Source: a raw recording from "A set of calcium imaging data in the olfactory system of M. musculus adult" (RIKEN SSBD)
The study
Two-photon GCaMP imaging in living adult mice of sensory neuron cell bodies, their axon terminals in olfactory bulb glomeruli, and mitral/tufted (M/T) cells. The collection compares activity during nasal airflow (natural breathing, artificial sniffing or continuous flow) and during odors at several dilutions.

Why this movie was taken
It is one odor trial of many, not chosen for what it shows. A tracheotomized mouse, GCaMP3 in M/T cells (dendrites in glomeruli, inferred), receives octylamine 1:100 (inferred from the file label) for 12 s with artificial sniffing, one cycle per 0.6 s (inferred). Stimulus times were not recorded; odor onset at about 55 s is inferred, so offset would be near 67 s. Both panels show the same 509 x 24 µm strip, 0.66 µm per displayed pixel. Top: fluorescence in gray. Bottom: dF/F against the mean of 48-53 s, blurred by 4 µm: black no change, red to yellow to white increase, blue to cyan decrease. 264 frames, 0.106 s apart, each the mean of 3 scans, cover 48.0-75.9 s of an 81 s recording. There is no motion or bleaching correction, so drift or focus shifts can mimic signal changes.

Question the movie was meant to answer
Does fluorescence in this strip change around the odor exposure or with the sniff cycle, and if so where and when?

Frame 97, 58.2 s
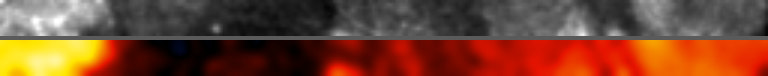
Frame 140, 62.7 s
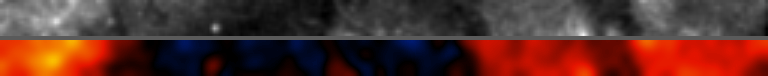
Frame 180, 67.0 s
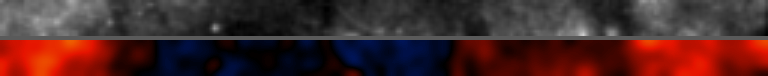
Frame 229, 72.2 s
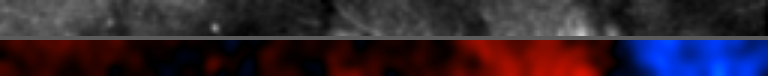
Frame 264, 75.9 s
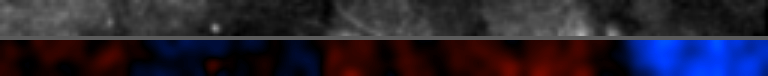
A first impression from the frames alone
A still odor-responsive glomerulus drops below its pre-odor level at offset and loses its sniff rhythm for at least 8 s. Frames: outer tufts are clearly raised and sniff-modulated until about 67.0 s, cross baseline near 67.3 s, then stay flat at about 20% below it to the end. This is deeper than the pre-odor sniff troughs (about 7-8% below the mean), so ongoing calcium that had survived between sniffs is also lost. The notes report the same deficit in three repeat trials. Inference: these tufts still followed odor sniffs just before offset, so simple exhaustion fits poorly. The long odor may have shifted the sensory neurons' operating range so that odor still drives them but air alone does not, or removing the odor may unmask long-lasting inhibition. The background does not predict this aftereffect on airflow responses.

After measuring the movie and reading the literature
One glomerulus ignores sniffs after strong odor
In four of four trials, when a 12-second strong odor ended, one patch of a mouse's smell center that had followed every sniff dropped below its earlier level and lost at least about 95% of its sniff rhythm for the remaining 9 seconds filmed, while other patches showed that sniffing continued.

The tests that would settle the cause could not be run: blank-valve trials, a flow trace, imaging of the sensory terminals, and a static reference channel. What follows is one glomerulus, one odor, one concentration and four trials.

Before odor, territories E and F rise and fall with each artificial sniff; F's amplitude is about 16% of baseline in the linearised gray panel. During octylamine F rises strongly and still follows every sniff. Within about half a second of the last large peak it falls through its pre-odor mean and settles on a flat floor until the excerpt ends, about 9 s later. In the dF/F panel the floor is -17 to -23%, against about -9% for the deepest pre-odor trough. The sniff rhythm drops to 2-5% of its former size. It is within noise in three trials; the fourth keeps a small residue above noise. All four trials show the drop, and all start from a normal baseline. The first reader's observation is confirmed.

Sniffing did not stop. D and E keep rhythm at the same frequency in four of four trials. D and A switch by about half a cycle at offset, whereas E keeps its old phase for about 3 s and then returns near the opposite phase, so a single jump of the sniffer cannot explain the changes; a weaker flow could contribute. Structures bordering F move 0.2 px or less. F's own image does change after offset, more than at pre-odor troughs. Different active structures are the likely reason, but there is no reference channel.

The reader took the floor below the troughs as loss of a further, ongoing calcium component. That is not required. Sniffs come every 0.6 s and the signal decays in 0.33-0.45 s, so transients overlap and troughs never reach the floor. Stopping them predicts drops of 0.31-0.88 of F0; 0.41-0.53 is observed. The lower predictions fall short, so an extra loss is not excluded.

Sensory adaptation is favoured: odor still drives the input but air alone does not. It fits reports that long odors reduce sensory drive and that M/T suppression usually mirrors less glutamate. Against it, F adapts little during odor, E behaves oppositely, and isolated wild-type sensory neurons recover quickly. Post-odor inhibition remains a real rival.

The likely source paper was not readable and may plot this series. The nearest paper opened reports rare complex offset responses in M/T glomeruli, but the passages read do not describe joint loss of level and airflow rhythm. It is a clear new case of a known kind.

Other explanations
1. Post-odor inhibition of M/T cells within or between glomeruli (about 28%). For: fast, flat and deep; D and E rise while F falls (4/4); D and A switch by about half a sniff cycle at offset, so circuit state changes. Against: not required by the depth. Not tested.
2. Delivered airflow or valve path changes at offset (about 12%, may coexist). For: no flow trace; phases change in D and A at once and in E later. Against: from 67.4 to about 70 s E keeps its pre-offset phase (-0.03 to -0.05 cycle) while D and A are already switched, so one common jump in sniff phase cannot explain it. A reduced flow amplitude is not excluded.
3. Focus, drift or bleaching (<3%). Against: gap and border structures next to F move 0.2 px or less, other territories about 1 px or less, baselines recover. For: F's own image changes after offset (apparent shift 2.5-3.4 px, correlation with the pre-odor image 0.81-0.88), and this does not occur at pre-odor peaks, troughs or during odor (shift 0.4 px or less, correlation 0.96-1.00). A change of the active structures is the likelier reason, but a very local focus change has no independent reference channel to exclude it.
4. Display scaling, averaging or excerpting (<1%). Both panels agree. Averaging 3 scans lowers a 1.67 Hz rhythm by only about 5% (calculated), equally before and after.
5. Simple exhaustion of the M/T cells (<3%). F made large sniff transients until the last odor sniff, 4/4.

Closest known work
Nearest opened: PMC8474650 (in part). M/T glomeruli imaged together with sensory input; 438/500 measurements return to baseline after odor, 2/500 show an off-increase followed by suppression, others odor suppression or polarity change. Same: unusual post-odor states of M/T glomeruli. Different: no excited-then-suppressed glomerulus with loss of airflow rhythm in the passages read. Left as new: level and sniff locking lost together after strong excitation, with the sniff clock shown to continue.
- PMC4585128 (in part): 30-s odor reduces later odor responses for minutes, attributed to sensory adaptation. Different: tests odor pulses, not air-driven activity.
- PMC8059884 (in part): M/T suppression nearly always accompanies reduced glutamate drive. Different: measured to 0.5 s after offset.
- PMC13116878 (in part): basal glomerular activity depends on airflow and sensory spiking; cites airflow responses in about 50% of sensory and 80% of M/T glomeruli. Different: no odor aftereffect in passages read.
- PMC7198493 (in part): repeated stimuli silence OMP-deficient sensory neurons; wild-type neurons keep firing and recover swiftly, which does not support easy silencing in normal mice.
- Keyword passages only: PMC6597857, PMC7378796, PMC3578271, PMC4672005, PMC3610170, PMC7335155, PMC3027679: no matching result; the last gave no match.

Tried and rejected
- Repeated frames (all 4 files) and zero clipping: none.
- Whole-field drift: rejected. F's own image change after offset remains as a caveat.
- Bleaching: baselines recover between trials.
- Sniffing stopped at offset: rejected. The lock-in that gives noise in F (3/4) gives rhythm above the null maximum in D and E (4/4 each).
- A single phase jump of the sniffer: rejected, since E keeps its phase while D and A switch.
- Separate tonic activity lost in addition to sniff responses: not required, not excluded.
- Complete absence of rhythm in all trials: narrowed, since FOV2_1 keeps a 5% residue above noise.
- E's apparent 1.6 Hz after offset: fading of the old phase and return about 0.4 cycle away, not a proven frequency change.

